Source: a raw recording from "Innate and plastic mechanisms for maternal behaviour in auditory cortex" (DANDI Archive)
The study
The authors image calcium in excitatory or inhibitory neurons of the auditory cortex of female mice while playing tones, pup distress calls and calls morphed to be faster or slower. They ask how much of the cortex's sensitivity to pup calls is innate, and how experience with pups and oxytocin shape it.

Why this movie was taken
The collection follows animals from the pup-naive baseline through co-housing with a mother and litter. This is virgin female NV25 (C57BL/6), co-housed, imaged in vivo 24 h before she first retrieved pups. Calls with changed intervals between syllables were played; the session label names calls p26 and 71b, both listed as prototypes, but sound times are not stored. Two-photon imaging of a calcium indicator (type not recorded) in inhibitory neurons; a cell brightens as calcium rises with firing. One grey panel, about 3.9 frames per s, 59 s cut from a longer recording (raw frames 340-573 of 820). Running mean of 3 frames (0.8 s) and slight spatial smoothing blur fast events; contrast is fixed. No motion or bleaching correction; scale not recorded; orientation uncertain.

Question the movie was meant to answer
Does the brightness of inhibitory neurons change while morphed pup calls are played, in which cells, when, and how alike are the cells?

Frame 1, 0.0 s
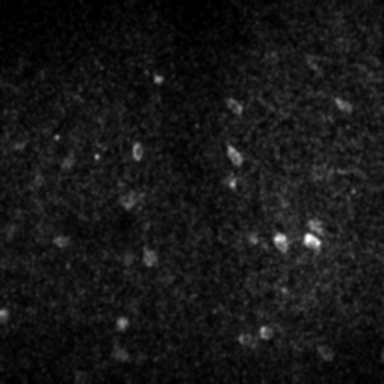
This is a sparse population of inhibitory neurons in the auditory cortex of a virgin female living with a mother and litter, one day before she first retrieves pups. These GABA-releasing cells are a minority of cortical neurons. In other work, sound drives them through neighbouring excitatory cells and, for some subtypes, directly through thalamic input; silencing the parvalbumin subtype degrades the timing code of mouse auditory cortex (PMC10356822). When they fire, calcium enters through voltage-gated channels and the indicator brightens, then fades over hundreds of milliseconds or longer as calcium is cleared. The experiment asks whether pup calls with altered syllable intervals recruit these cells, and whether they respond together or individually.

At this moment roughly twenty cell bodies stand out from a dim, grainy neuropil, well separated as expected for interneurons. Several, such as the upright oval cell in the left half, show a darker centre, consistent with indicator excluded from an intact nucleus. Two near neighbours are far brighter than the rest, while most somata are faint. The same two cells are also among the brightest in two other recordings from this mouse, which favours heavier expression or resting calcium as part of the reason, but recent firing would look the same in one frame. Only changes within each cell over time can tell these apart, and sound times are unknown.

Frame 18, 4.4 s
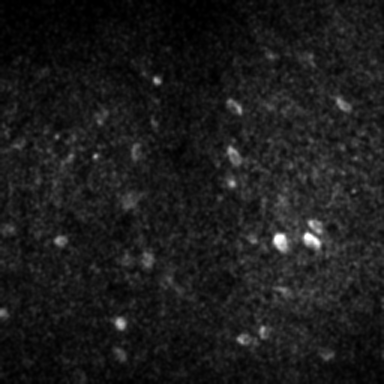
Individual inhibitory neurons raise their calcium at slightly different moments, first among the cells on the left and then around the bright pair. The small cell in the lower left quarter dips to its lowest near 0.5 s, starts up at about 2.3 s and reaches more than twice that level by 3.1 s, then slips back by 4.4 s. The small soma near the left edge nearly vanishes into the neuropil by 2.0 s, doubles by 3.3 s and stays up, and a fainter soma at the left margin rises with it. The left cell of the close pair near the bottom edge peaks near 2.8 s. The left member of the bright pair joins later, from about 3.8 s, and gains about half again by 4.4 s. Its partner and the neuropil around both gain more modestly, although saturation hides part of the partner's change.

A cluster of rises on one side within a second, then one around the bright pair, would fit cells with partly shared inputs or sound preferences, but without sound times they could equally be spontaneous firing. The oval cell in the left half flickers up at 1.5 s and then fades. Reduced firing could explain that, but its outline also changes, so a slight focus shift is as likely. Opposite changes in different cells argue against a uniform brightness change.

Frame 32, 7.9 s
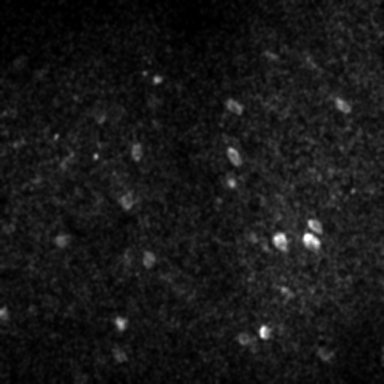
Activity shifts between individual inhibitory neurons: one raises its calcium while others recover. Near the bottom edge, the right-hand member of a close pair of small somata brightens by 6.1 s, loses most of that gain by about 7.2 s, then reaches its highest level so far at 7.9 s. Its immediate neighbour does not follow and ends dimmer. This two-step rise suggests renewed firing before calcium had fully cleared, although the averaging hides individual bursts.

The small soma near the left edge, which had stayed raised, flares again near 5.6 s and then fades through 7.7 s. The small cell in the lower left quarter has its own second rise slightly later, at 6.4 s, and is falling by 7.9 s. The bright pair peaks near 4.6-4.9 s together with the surrounding neuropil, and the left member then loses most of its rise. These declines fit calcium being pumped out after firing slows; the pair and the neuropil fading together suggests that a shared drive has ended, though a small focus change may contribute.

Adjacent cells behaving differently argues for cell-specific drive, whether from calls or spontaneous activity.

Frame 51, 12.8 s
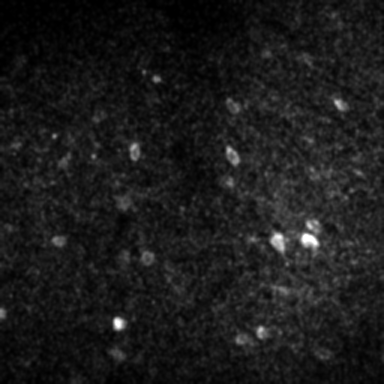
The inhibitory network quietens, then several cells and the surrounding neuropil become active at about the same time. The right-hand cell of the close pair near the bottom edge loses about a third of its brightness by 8.7 s and holds near that level, as expected when strong firing slows and calcium is cleared. The small somata near the left edge and at the left margin brighten only briefly, around 9.0-9.5 s. The small cell in the lower left quarter reaches a low around 9.5-10.2 s, then climbs sharply by 12.0 s and has tripled by 12.8 s. The faint cell just below it does not follow, so renewed firing is more likely than a focus change.

From about 12.0 s both members of the bright pair and the neuropil around them also brighten, so part of the partner's signal does vary, beyond steady expression. This overlap could reflect shared input from a call or from arousal. However, the tissue shifts slightly and some somata, including the pair's upper neighbour, show clearer dark nuclei, so movement probably contributes to these weaker changes.

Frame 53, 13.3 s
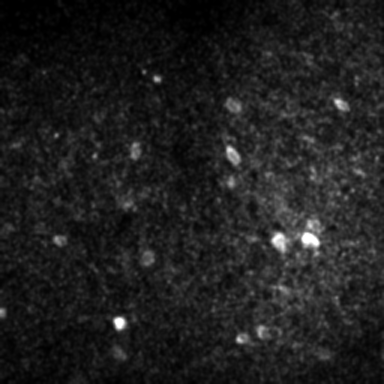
The inhibitory activity that began around 12 s intensifies and spreads through the fine processes around the bright pair. Over half a second the neuropil on that side of the field gains about a quarter, while the opposite side gains far less, and both members of the pair brighten. The spindle-shaped cell at upper right, the elongated oval cell and the left cell of the close pair near the bottom edge rise with them, the last two by around 40 per cent. The small cell in the lower left quarter keeps climbing and begins to saturate, so calcium entry still exceeds clearance there. If only inhibitory neurons carry the indicator, this diffuse signal comes from their dendrites and axons, plus somata out of focus. A rise across many processes and somata fits input shared by neighbouring cells, from a call or from a change in arousal.

The response is not uniform: the right-hand cell of the close pair does not join, and the oval cell in the left half fades. The tissue also shifts a little sideways, so a tilt in focus could explain part of this regional difference, but hardly a rise in so many cells and their processes at once.

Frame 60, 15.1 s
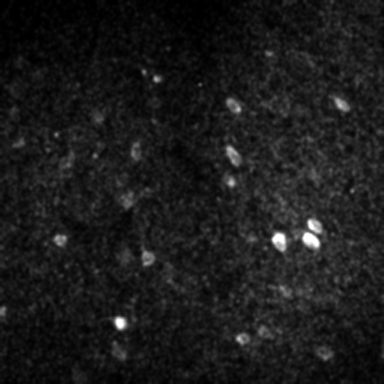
The shared activity around the bright pair comes in a second pulse before it starts to subside. The neuropil there stays high, rises again near 14.6 s and falls only in the last half-second, and both members of the pair regain strength with it. The pair's upper neighbour gains most, by nearly half between 13.6 and 15.1 s, turning from a ragged ring into a compact, bright oval. The small cell in the lower left quarter dips slightly near 14.5 s and recovers, so its firing probably continues. Two pulses about a second apart could be two sounds or two bursts of shared drive, but sound times cannot show which.

Other cells already recover: the left cell of the close pair and the elongated oval cell dim by 15.1 s, and the close pair's right-hand cell fades to a low. Different cells therefore leave the episode at different times.

Focus may still contribute. The round cell left of centre brightens and gains a short process from about 14.6 s, and other outlines change. But the tissue is steady sideways here, and a change in depth alone would not readily raise so many somata and the neuropil together, so calcium entry is the likelier main cause.

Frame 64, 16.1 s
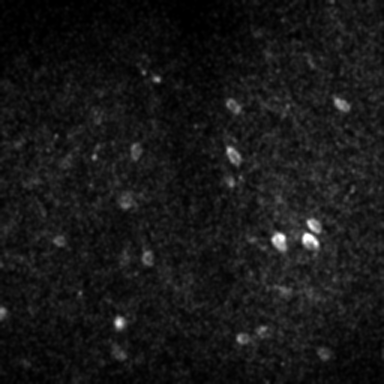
Several inhibitory neurons now lose calcium together, as expected when the firing that began around 12 s subsides and pumps and exchangers clear the ion. The small cell in the lower left quarter, which had held its rise longest, dims steadily from 15.4 s and is clearly fainter by 16.1 s, though still above its earlier lows. The neuropil around the bright pair keeps fading, and both members of the pair dim, so darker areas that probably mark their nuclei emerge from somata that had looked almost uniformly bright, partly because of display saturation.

Focus still contributes. The round cell left of centre loses its short process by 15.9 s, and the small soma below the elongated oval cell fades while a speck appears beside it. The elongated oval cell holds its level with a clearer rim, and the right-hand cell of the close pair near the bottom edge stays at its low, so the decline is not uniform. The lower-left cell's fall is the best evidence for clearance; whether a call's end caused it is unknown.

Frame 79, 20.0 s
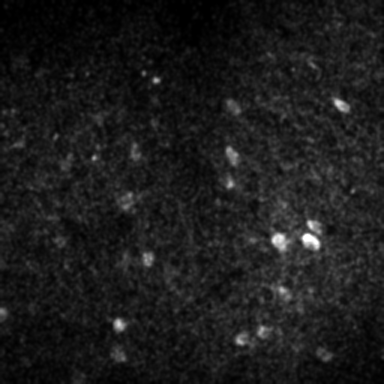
The inhibitory network falls to a lull, then several neurons and the surrounding neuropil brighten again together. The small cell in the lower left quarter finishes its decline by 16.9 s and stays low through about 18.7 s, consistent with calcium clearance after firing slows. It then recovers modestly by 20.0 s, well short of its 12-15 s level.

At 20.0 s the bright pair, the neuropil around it, a faint soma below it, the spindle-shaped cell at upper right and the left cell of the close pair near the bottom edge all gain signal. The last three gain about half or more within half a second. The faint soma had already emerged at 17.9-18.7 s and dimmed at 19.5 s, so it may have its own timing. Much the same set of cells rose together near 13 s, so a recurring shared input, from a call or from arousal, is a reasonable explanation. The elongated oval cell and the cell above it lose their clear rims at the same moment without dimming much, so a focus shift may contribute to small changes but hardly to a rise in so many cells.

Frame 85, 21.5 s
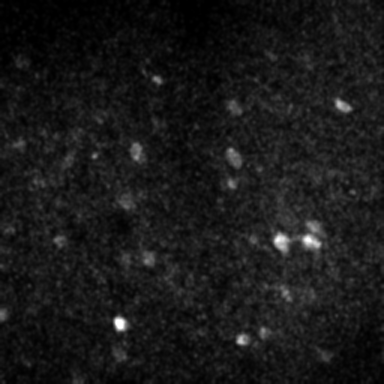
The shared rise around the bright pair is brief, while the small cell in the lower left quarter keeps gaining calcium. The spindle-shaped cell at upper right reaches about twice its 19.5 s level at 20.5 s and has lost most of that gain's first half by 21.5 s. The neuropil and the faint soma below the pair peak with it and then fade steadily. The lower-left cell climbs through 20.7 s and remains near its highest level at 21.5 s, so its firing probably outlasts the regional event. As at 12-16 s, it stays raised while the neuropil fades, but two episodes cannot show whether both are call-driven.

In the close pair near the bottom edge, the left cell, which rose with the shared event, stays high to 21.2 s as its right neighbour dims, again suggesting separate drive.

Some of the regional decline is probably movement rather than clearance. As the pair's right member and its upper neighbour dim and blur, a fine bridge emerges between the bright pair, the oval cell in the left half becomes clearer, and the somata shift together. The bridge is therefore more likely a process entering focus than newly active.

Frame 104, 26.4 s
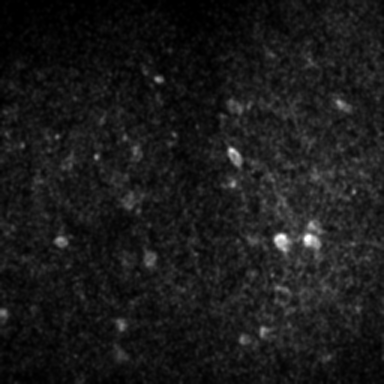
The small cell in the lower left quarter stops firing or fires far less, and its calcium clears. It loses most of its brightness by 23.0 s, fades a little more by 24.1 s, then stays low. The fast drop with a slower tail fits clearance after drive ends, and the faint cell just below barely changes, which argues against focus alone. This fall is quicker than the one after 15 s, so the earlier decline probably included some continued firing.

In the close pair near the bottom edge, the left cell declines while the right one brightens briefly at 23.0 s and then fades, another sign of separate drive.

At 26.4 s the neuropil on the right brightens and a small soma near the left edge, faint since 22.3 s, rises clearly, without the lower-left cell joining. Shared input could begin here, but the elongated oval cell's sharper rim and newly distinct fine processes suggest focus contributes too.

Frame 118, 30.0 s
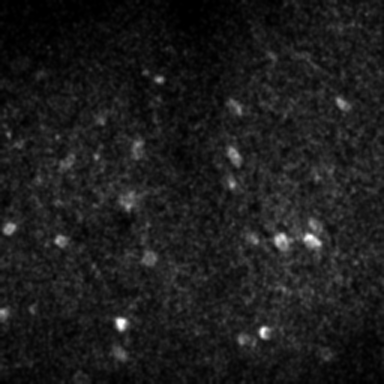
Inhibitory neurons across the lower-left cell's side of the field fire almost together, the clearest joint activation so far. After a lull to 28.7 s, the small cell in the lower left quarter and the right-hand cell of the close pair near the bottom edge both jump in calcium by 29.4 s and climb further by 30.0 s, more than doubling. A soma at the left margin emerges faintly at 28.7 s and brightens with them about threefold, and its small neighbour near the left edge nearly doubles. The faint cell below the lower-left one gains about half, and the neuropil on this side rises by more than a third. So many somata and processes rising within about a second suggests shared input, perhaps a call or arousal.

Recruitment is regional rather than random. The bright pair does not join and the neuropil around it gains little, unlike at 13 and 20 s. The close pair's left cell gains only modestly. The elongated oval cell dims and loses its rim, so focus shifts again and may contribute to the weaker gains, but hardly to the large ones.

The possible event at 26.4 s was brief: the left-edge soma dimmed by 26.9 s and the neuropil faded within about a second.

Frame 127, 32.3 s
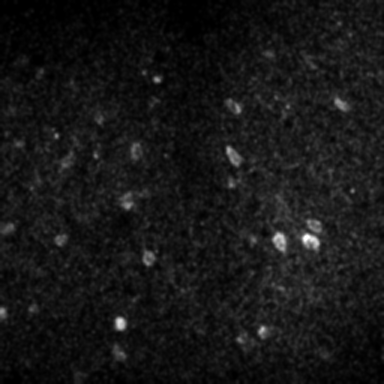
The inhibitory neurons that rose together near 29.4 s now recover at different rates, so a shared start does not mean a shared time course. The right-hand cell of the close pair near the bottom edge falls first, dimming by 30.7 s and clearly lower by 31.2 s, then flickers up once more near 31.7-32.0 s. The soma at the left margin holds to about 31.0 s and loses half its brightness by 31.7 s, while the small soma beside it holds until about 31.5 s. The neuropil around them fades over the same interval. The small cell in the lower left quarter dims only from about 32.0 s, though display saturation could hide an earlier decline. Its long signal, as after 12 s and 20 s, suggests prolonged firing or slow calcium clearance in that cell.

The round cell left of centre, the elongated oval cell and the bright pair's upper neighbour gain clear rims around dark nuclei from about 30.7 s. That points to a small focus shift rather than new firing, and it may exaggerate some declines, but hardly explains their staggered order.

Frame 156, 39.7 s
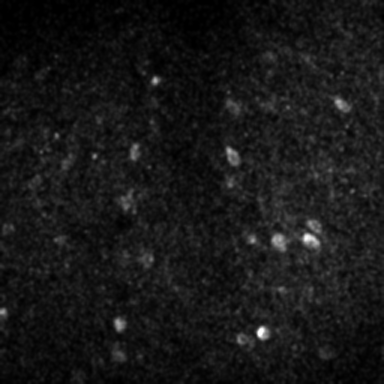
Inhibitory neurons that rose together near 29.4 s now follow partly separate time courses, so that joint activation did not mark a fixed ensemble. All the clearest responders are low by 33.5 s. The right-hand cell of the close pair near the bottom edge then gains calcium first, peaking at 34.8 s, while its left neighbour stays dim. Within about half a second the small cell in the lower left quarter, the spindle-shaped cell at upper right and the small soma near the left edge start to rise too, more slowly, so this may be a weaker shared event. The lower-left cell peaks near 36.4 s, below its 29-32 s level, and the spindle cell near 37.4 s. The close-pair cell is back down by 36.4 s and climbs again, this time without the lower-left cell, to its highest level so far at 39.4-39.7 s.

The close-pair cell's peaks near 30, 35 and 40 s could reflect repeated calls, but three peaks without sound times cannot exclude spontaneous firing. Between 37.1 and 39.7 s, the round cell left of centre loses its rim, so focus probably shifts again. That could explain weak changes, including the faint soma brightening beside the bright pair, but not the strong, opposing ones.

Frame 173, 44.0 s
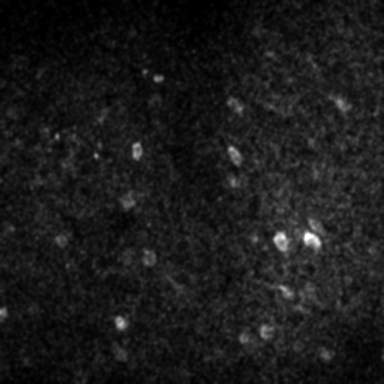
The right-hand cell of the close pair near the bottom edge stops its strong firing, and its calcium clears over about three seconds. It dims unevenly from 40.2 s to a low near 43 s, then shows a pale rim around a probable nucleus at 44.0 s. Its left neighbour brightens briefly near 41.7 s instead, so focus alone is unlikely to explain the fall. The small cell in the lower left quarter loses what remained of its earlier rise by 41.0 s, stays low, and begins to brighten only at 44.0 s.

The faint soma below the bright pair emerges with a short process at 42.0 s and is clearest at 44.0 s, when both bright-pair members and the nearby neuropil also gain signal. That could be the start of another local episode of shared input, like that near 20 s. However, the tissue shifts sideways near 42 s, the oval cell in the left half and other distant somata gain clearer rims and a separate fine process appears, so a new focal plane probably contributes.

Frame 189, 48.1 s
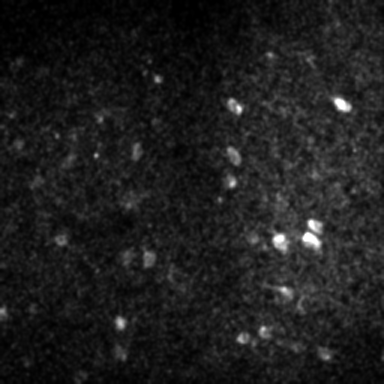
The spindle-shaped inhibitory neuron at upper right begins its strongest firing so far, as part of a shared episode around the bright pair. The neuropil and both bright-pair members rise first, peaking near 44.5-44.8 s. The small cell in the lower left quarter climbs by 44.5 s, and the spindle cell jumps from 44.8 s and more than doubles by 45.3 s. The spindle cell eases at 46.1 s and is high again at 48.1 s, which suggests renewed firing before calcium cleared. The lower-left cell holds to about 46.6 s, then falls to near its earlier level by 47.6 s. A shared start with different durations repeats the pattern after 29.4 s with different partners: the right-hand cell of the close pair near the bottom edge and the left-margin soma do not join clearly. The spindle cell, bright pair and lower-left cell also rose together near 13 and 20 s, so overlapping groups with recurring members fit better than one fixed ensemble.

Toward 48.1 s the neuropil, the bright pair, its upper neighbour and the faint soma below it brighten in a second wave. The oval cell in the left half dims and loses its rim, so focus probably contributes, but it hardly explains the spindle cell's abrupt gain.

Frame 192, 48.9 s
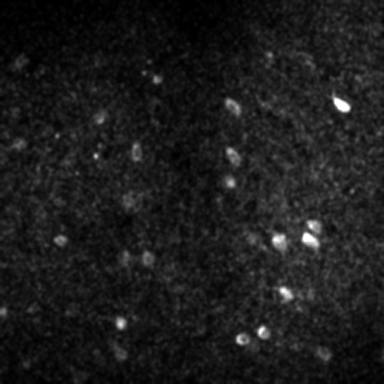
The tissue probably shifts in depth again, so most changes over this 0.8 s say little about firing, but the spindle-shaped neuron at upper right still appears strongly active. Its soma fills in and is the brightest in the field by 48.9 s, with a short process now visible at one tip. It gains as the bright pair and its upper neighbour dim, so continued calcium entry is likely, though better focus may add to the gain and saturation hides its peak.

The faint soma below the bright pair grows brighter and more compact, but its long process and the separate fine process nearby fade together. Both cells of the close pair near the bottom edge and the oval cell in the left half show clearer rims around dark nuclei. A new focal plane explains these matched changes better than shared firing, although the faint soma and the close pair's right-hand cell may also be active. The small cell in the lower left quarter changes little.

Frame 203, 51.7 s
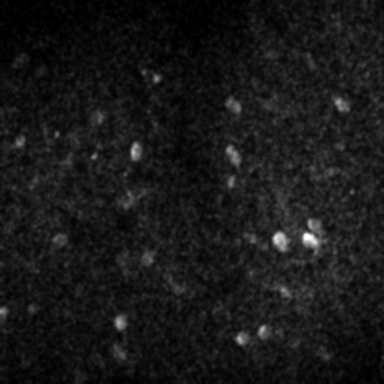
The spindle-shaped inhibitory neuron at upper right ends its long active period, and its calcium clears. After about five and a half seconds at a raised level, it is still bright at 50.2 s, drops clearly by 50.7 s and fades further to 51.7 s, with its short process lost from view. The fall over about 1.5 s fits pumps and exchangers removing calcium once firing slows, although saturation could hide an earlier start. The faint soma below the bright pair dims at 49.4 s, partly recovers by 50.0 s, then also fades, so the two cells may be losing shared drive.

Both members of the bright pair dip to their lowest near 49.7-50.2 s and recover by 51.2 s, while the oval cell in the left half brightens. Many outlines change with this dip, so it is probably a brief focus shift rather than a pause in firing. The shift ends as the spindle cell falls and could exaggerate that fall, but hardly explains all of it, because the spindle cell keeps dimming after the pair has recovered. The lower-left cell, which had lost most of its rise before 48 s, dims only slightly.

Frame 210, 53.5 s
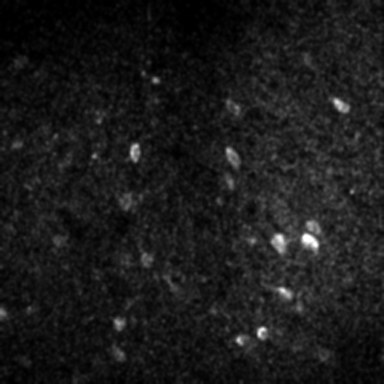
The spindle-shaped neuron at upper right and the faint soma below the bright pair regain signal together, about two seconds after both faded. Both stay low to 52.2 s, then brighten by 53.0 s and further by 53.5 s, the faint soma again with a process at its tip. The bright pair and the neuropil around it gain about a quarter at the same time, and the right-hand cell of the close pair near the bottom edge nearly doubles from its 52.2 s level. A renewed shared drive could raise calcium in all of them. However, that close-pair cell sharpens into a bright rim around a dark nucleus, the oval cell in the left half is bright and sharply outlined, and the tissue drifts slightly. Much the same combination appeared at 48.9 s, so tissue returning to a similar depth may explain part of this pairing, though less easily the rise in diffuse neuropil.

The small cell in the lower left quarter dims briefly at 52.7-53.0 s and is back near its 52.2 s level by 53.5 s, so it does not take part.

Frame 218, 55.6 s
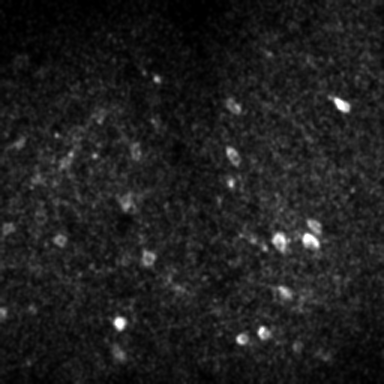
Many inhibitory neurons on the lower-left cell's side fire together, and the spindle-shaped neuron at upper right joins them. The spindle cell eases at 54.0-54.5 s, then gains from 54.8 s. The small cell in the lower left quarter rises from 55.0 s and has more than doubled by 55.6 s. The soma at the left margin reappears, the small soma near the left edge and the faint cell below the lower-left one brighten by about half or more, and a fine process and the neuropil on that side light up. These are largely the cells that rose together near 30 s, so that group recurs. Both cells of the close pair near the bottom edge also gain. Such distant cells rising within about half a second probably share an input, perhaps a call or arousal, but without sound times the recurrence cannot show which.

The neuropil around the bright pair, already raised since about 53.5 s, does not rise further, and the faint soma below the pair stays below its 54.0 s peak, so the two sides of the field peak at different times.

The oval cell in the left half fades as the round cell left of centre gains a clear rim. A focus shift may account for these opposing changes, but hardly for so broad a rise.

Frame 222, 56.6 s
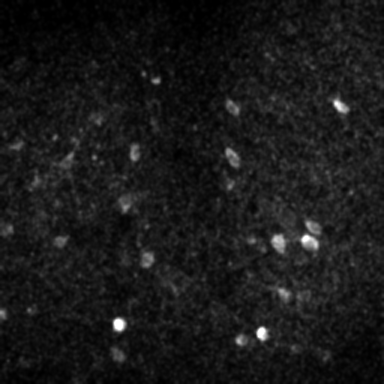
The neurons that rose together near 55 s now part ways. The spindle-shaped cell at upper right has been losing calcium since about 55.8 s and is clearly dimmer by 56.6 s, while the small cell in the lower left quarter stays at its high level, with saturation hiding any further gain. The faint cell below it, the somata near the left edge and margin and the neuropil on that side are already fading. After the shared rise near 44.8 s the order was reversed, with the lower-left cell falling first, so neither cell's duration is fixed by a common start.

In the close pair near the bottom edge, the right-hand cell, rising since about 55.3 s, fills in and reaches its brightest level so far as its left neighbour dims, probably through sustained firing of its own.

Focus also shifts: the round cell left of centre loses its rim, the oval cell in the left half regains an outline, and the lowest soma in the column of three fades. That shift may explain part of the bright pair's dimming and exaggerate the spindle cell's decline, but it is less likely to explain the close pair's opposite changes.

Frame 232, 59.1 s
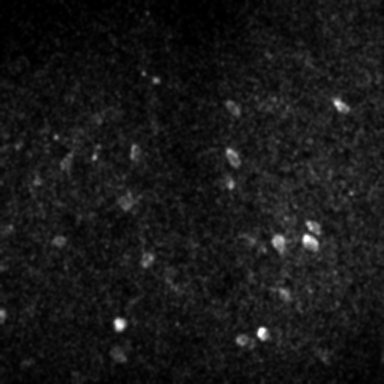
The two most active inhibitory neurons begin to recover as the recording ends. The right-hand cell of the close pair near the bottom edge holds its highest level of the recording from about 56.6 to 58.1 s, and the small cell in the lower left quarter stays high with a brief dip near 57.3 s. Both then dim modestly by 59.1 s, still well above their earlier lows. Slowing firing and calcium clearance would explain this, although saturation could hide an earlier start. The soma at the left margin and the neuropil around it flicker up once more near 58.1 s, and the spindle-shaped cell at upper right, low at 57.9 s, partly recovers by 58.4-58.6 s and eases again, possibly from brief renewed firing. The bright pair changes little.

Focus still shifts: the lowest soma in the column of three sharpens while the faint soma below the bright pair fades, so small declines are uncertain.

Over the minute, inhibitory neurons changed strongly in recurring, overlapping groups, one around the bright pair and one on the lower-left cell's side, with durations that differed from cell to cell. That fits partly shared input, but without sound times it cannot be assigned to calls.

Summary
In the auditory cortex, inhibitory neurons release GABA; in other work, silencing the parvalbumin subtype degrades the cortex's timing code (PMC10356822). Their firing admits calcium, which pumps and exchangers then clear. Here several cells changed three-fold or more. The small cell in the lower left quarter had repeated calcium rises, near 3 and 6 s, 12–16, 20–22 and 29–32 s, a weaker one near 35–37 s, at 44–47 s, and from 55 s to the end. Shared episodes took two main forms. Around the bright pair, neuropil rose by about 30–70 per cent near 13–15, 20, 44–48 and 54 s, usually with the pair and the spindle-shaped cell. On the lower-left cell's side, neuropil and several somata, including one at the left margin, rose together near 30 and 55.6 s. The spindle cell stayed high for about five and a half seconds, until 50.4 s. The close pair's right-hand cell peaked near 8, 30, 35 and 39.4 s and, most strongly, at 56.6–58 s. Starts were often shared, recoveries often not, which fits shared drive plus cell-specific firing or clearance. Repeated focus shifts make weaker changes uncertain.

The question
Partly answered. Inhibitory neurons do change brightness, and selectively. The lower-left cell is bright at 15.1, 30.0 and 59.1 s but lower at 0.0 and 48.9 s. The spindle-shaped cell peaks around 48.6 s. The close pair's right-hand cell is dim at 15.1 s but bright at 30.0 and 59.1 s. The bright pair varies less, up to about 1.8-fold in its left member, with saturation hiding part of the right member's change. The cells are not alike: they share many onsets in overlapping groups, but durations differ, and adjacent cells often diverge. Whether morphed calls caused any of this is not answered, because sound times are missing. A weak tendency of the neuropil on the lower-left cell's side to rise at about 5 s intervals would fit a regular sound schedule, but it is only suggestive. Averaging, saturation and focus shifts also limit exact timing and amplitude.

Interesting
1. Overlapping groups: the lower-left and spindle cells rose within about a second of each other near 13, 20, 45 and 55 s, more similarly overall than any time-shifted comparison. The lower-left cell also rose with the left-margin soma and its neighbours near 30 and 55.6 s. This could reflect overlapping sound inputs or arousal. I am fairly confident that the sharing is real, but not of its cause. Longer recordings with sound times, silent trials and pupil or movement tracking would test it. In another recording from this mouse, with pitch-shifted calls, neuropil rises recurred clearly every 10.2 s, as a sound schedule might produce, so aligning both recordings to sound onsets is the direct test.

2. Long, variable signals: the lower-left and spindle cells stayed raised for seconds, yet the lower-left cell lost most of its signal within about 1.5 s near 22–23 s. That suggests sustained firing more than slow clearance alone. Confidence is moderate. Cell-attached recording during imaging, with depth correction, would separate the two.

3. Independent neighbours: the close pair's two cells varied almost independently rather than in strict opposition; the left one followed the spindle cell and neuropil more closely than its own neighbour. They could be different interneuron subtypes or prefer different sounds. I am fairly confident that they differ, but not why. Staining the same cells for parvalbumin, somatostatin and VIP after timed tones and calls would test both ideas.

